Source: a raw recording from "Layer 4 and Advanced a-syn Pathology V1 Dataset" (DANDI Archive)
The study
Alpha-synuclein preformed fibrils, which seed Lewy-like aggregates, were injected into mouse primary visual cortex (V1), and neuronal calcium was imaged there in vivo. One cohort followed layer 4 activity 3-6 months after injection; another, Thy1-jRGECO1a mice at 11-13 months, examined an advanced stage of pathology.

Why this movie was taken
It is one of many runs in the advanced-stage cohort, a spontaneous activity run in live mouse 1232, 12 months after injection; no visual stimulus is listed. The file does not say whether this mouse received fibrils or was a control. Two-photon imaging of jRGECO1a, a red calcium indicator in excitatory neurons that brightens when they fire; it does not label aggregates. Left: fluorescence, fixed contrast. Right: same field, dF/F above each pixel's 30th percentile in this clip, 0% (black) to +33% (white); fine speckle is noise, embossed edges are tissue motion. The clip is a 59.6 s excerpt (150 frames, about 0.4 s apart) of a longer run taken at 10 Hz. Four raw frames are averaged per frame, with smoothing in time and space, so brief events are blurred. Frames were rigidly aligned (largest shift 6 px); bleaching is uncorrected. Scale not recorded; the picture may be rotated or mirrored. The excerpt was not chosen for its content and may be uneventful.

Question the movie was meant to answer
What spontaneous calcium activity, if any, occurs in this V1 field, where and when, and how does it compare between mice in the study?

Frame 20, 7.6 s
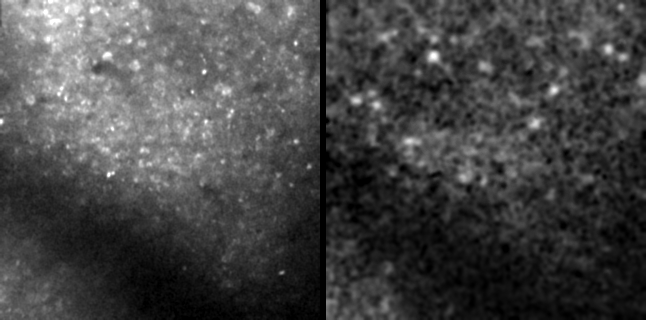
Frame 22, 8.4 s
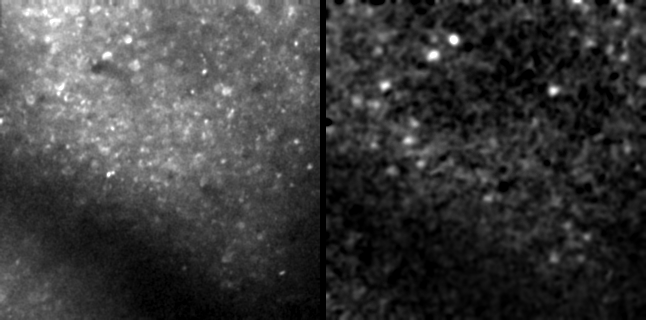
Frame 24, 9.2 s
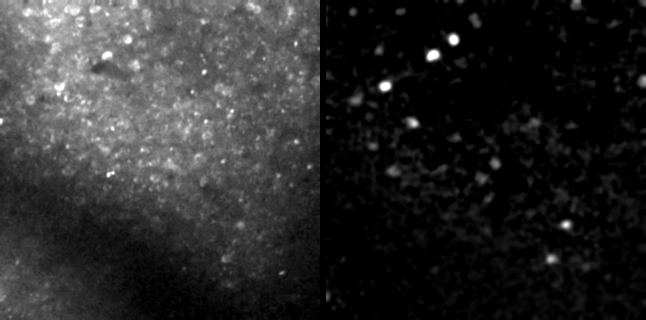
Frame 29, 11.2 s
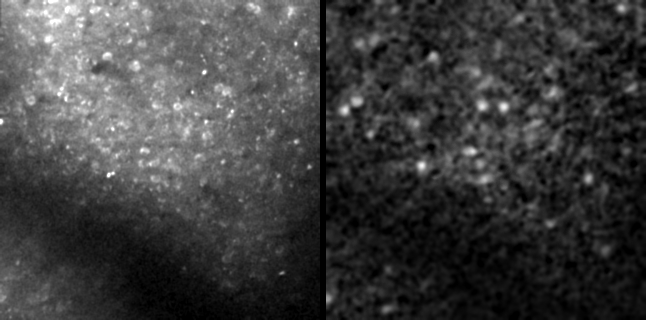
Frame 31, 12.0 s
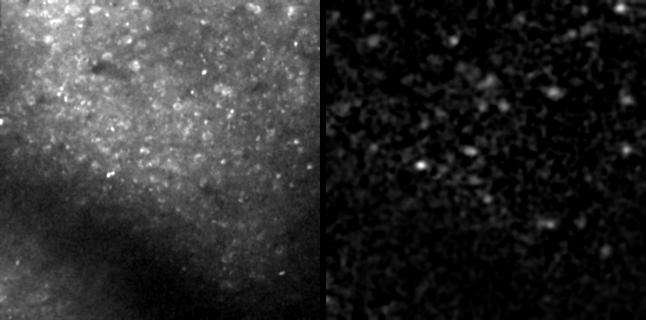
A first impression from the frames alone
Two distant small sources repeatedly become active together. Seen: both sources stand out at 4.8, 25.2, 34.0, 48.8-49.2 and 53.6-54.0 s, with darker, silent tissue between them. Each also fires alone: the central one at 6.4, 18.8 and 27.6 s, the right one at 50.8, 54.4 and 59.6 s. Earlier analysis put the coincidences above chance alignment. Inference: shared input or a direct or multi-step connection, loose because either can lag. Two cross-sections of one neuron's processes are less likely, because each fires independently.

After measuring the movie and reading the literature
Two distant spots in visual cortex flash together
In one minute of spontaneous activity in one mouse, two small spots a quarter of the picture width apart lit up together five times, more than chance alignment gives, but each also lit up alone, and the movie cannot tell two linked neurons from two branches of one neuron.

One pair of spots, in one minute of one mouse, lit up together five times. Five of the right spot's six events were shared; for the central spot it was five of six or five of eight, depending on the detector. The spots lie 84 pixels apart along the edge of the vessel shadow. The decisive tests for what they are, the full 10 Hz run, a second recording of this field and a depth stack, are not available.

The coincidence is real, with a caveat. The traces correlate at 0.62, and none of 139 time shifts came near. But the pair was picked by eye. Corrected for all pairs, the loosest source list gives p = 0.16 and other lists 0.005 to 0.09, smaller when sources must be active repeatedly. The stronger test asks for the same pairing in both halves of the clip: it holds (0.69 and 0.71), and none of 400 shuffled fields matched it, although two other pairs in the real field did as well or nearly so or better (rank 3).

Could processing have made it? Averaging four frames, smoothing in time and showing a 60 s excerpt blur timing and limit the count, and the excerpt cuts the last event. They do not create events at two separate places; the surrogates keep the same smoothing. Residual motion, neuropil and a ghost image do not account for the pairing.

Each spot also fires alone: central at 18.6 and 20.8 s, right at 59.6 s. Two other right-spot solos in the finding are decay tails, and the central 6.4 s event is weakly shared. Neither leads consistently.

Two neurons sharing input (50%) and two branches of one neuron (40%) remain open. The right-only event favours two neurons; its shape matches the spot's other events, but it is a single event at the clip's end. No other source joined three or more of the five events, which favours one neuron. In V1 layer 5 cells, sibling branches correlate at 0.92 and weaker events often do not reach the tuft (PMC6974354), so solo events do not exclude one cell. The noise-corrected value here is about 0.81. Cause and mechanism are untested.

The pair could not be followed elsewhere (0 of 5 movies share the field); pairs of this kind appear in 2 of 5. Co-active pairs and correlated branches are already known. Treatment is not recorded, so nothing here bears on alpha-synuclein.

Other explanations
1. Two processes of one neuron, about 40%. For: exclusive pairing (0 of 135 other sources in 3 or more joint events); same-frame events; footprints A 5-6 px and B 5-8 px against 8-11 px for the large source at (107,55); Thy1-jRGECO1a expression typically higher in layer 5. In V1 layer 5 neurons about 40% of somatic events attenuate on the way to the tuft (PMC6974354), which could give A-only events. Against: B's large solo event; noise-corrected r 0.81; sibling branches there correlate at 0.92 with 3% branch-specific events; no joining process visible in the joint-event image, though it could lie out of plane. The first reader's reason for disfavouring this, that each fires independently, is weaker than stated because two of three listed B solos are decay tails.
2. Chance alignment picked from many pairs, about 5%. For: p = 0.16 and 0.07-0.09 under loose source rules. Against: p = 0.005-0.028 among repeat-active sources; 0 of 400 in the both-halves test.
3. Tissue motion or neuropil, under 3%. Ring traces are strongly correlated with each other (0.82) and quiet-period r is 0.29-0.32 (not above its own shift null, fraction 0.10), so some shared background exists; but ring-subtracted r is 0.62 and r after removing motion, alignment and brightness is 0.64.
4. Displaced ghost image, under 2%. Against: solo events; no other source has a partner at that displacement. For: static autocorrelation there (0.034) is among the top of 52 local maxima.
5. Alpha-synuclein effect: not assessable; treatment not stored.

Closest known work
Nearest: PMC6974354 (passages opened), separated V1 tuft branches of one layer 5 neuron co-active at r 0.92, 3% branch-specific, about 40% of somatic events attenuated. Same: separated spots repeatedly co-active in V1. Differs: known morphology, GCaMP6, higher correlation (peak amplitudes).
PMC8376248 (passages opened): co-active V1 layer 2/3 pairs and ensembles found with circular-shift surrogates. Same test idea; identified cells, long runs.
PMC4338011 (passages opened): mean spontaneous V1 pair correlation awake 0.023; a population average.
PMC12121936 (passages opened): distant ROIs of one neuron grouped by correlation; CA1 axons.
PMC8643497 (passages opened): striatal fibrils raise S1 pair correlation during whisking, not in stationary epochs; group comparison.
PMC6181368 (passages opened): Thy1-jRGECO1a lines; background.
Left as new: only that one such pair occurs in this field.

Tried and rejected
Motion, alignment quality and global brightness, gross focus change, neuropil ring, fixed-displacement ghost. Centroid shift in A's solo events: up to about 1 px, similar to joint-event scatter, inconclusive. Different source under B at 59.6 s: footprint similar, not supported. Consistent lag: none. Same field in other movies: not found with mirror and limited rotation and scale.
Withdrawn: my earlier '2 such pairs against 0.1 expected' in this movie. The other pair uses a point 12 px from B that runs opposite to B (r -0.43), possibly B's filter surround or noise, so one clean pair remains.

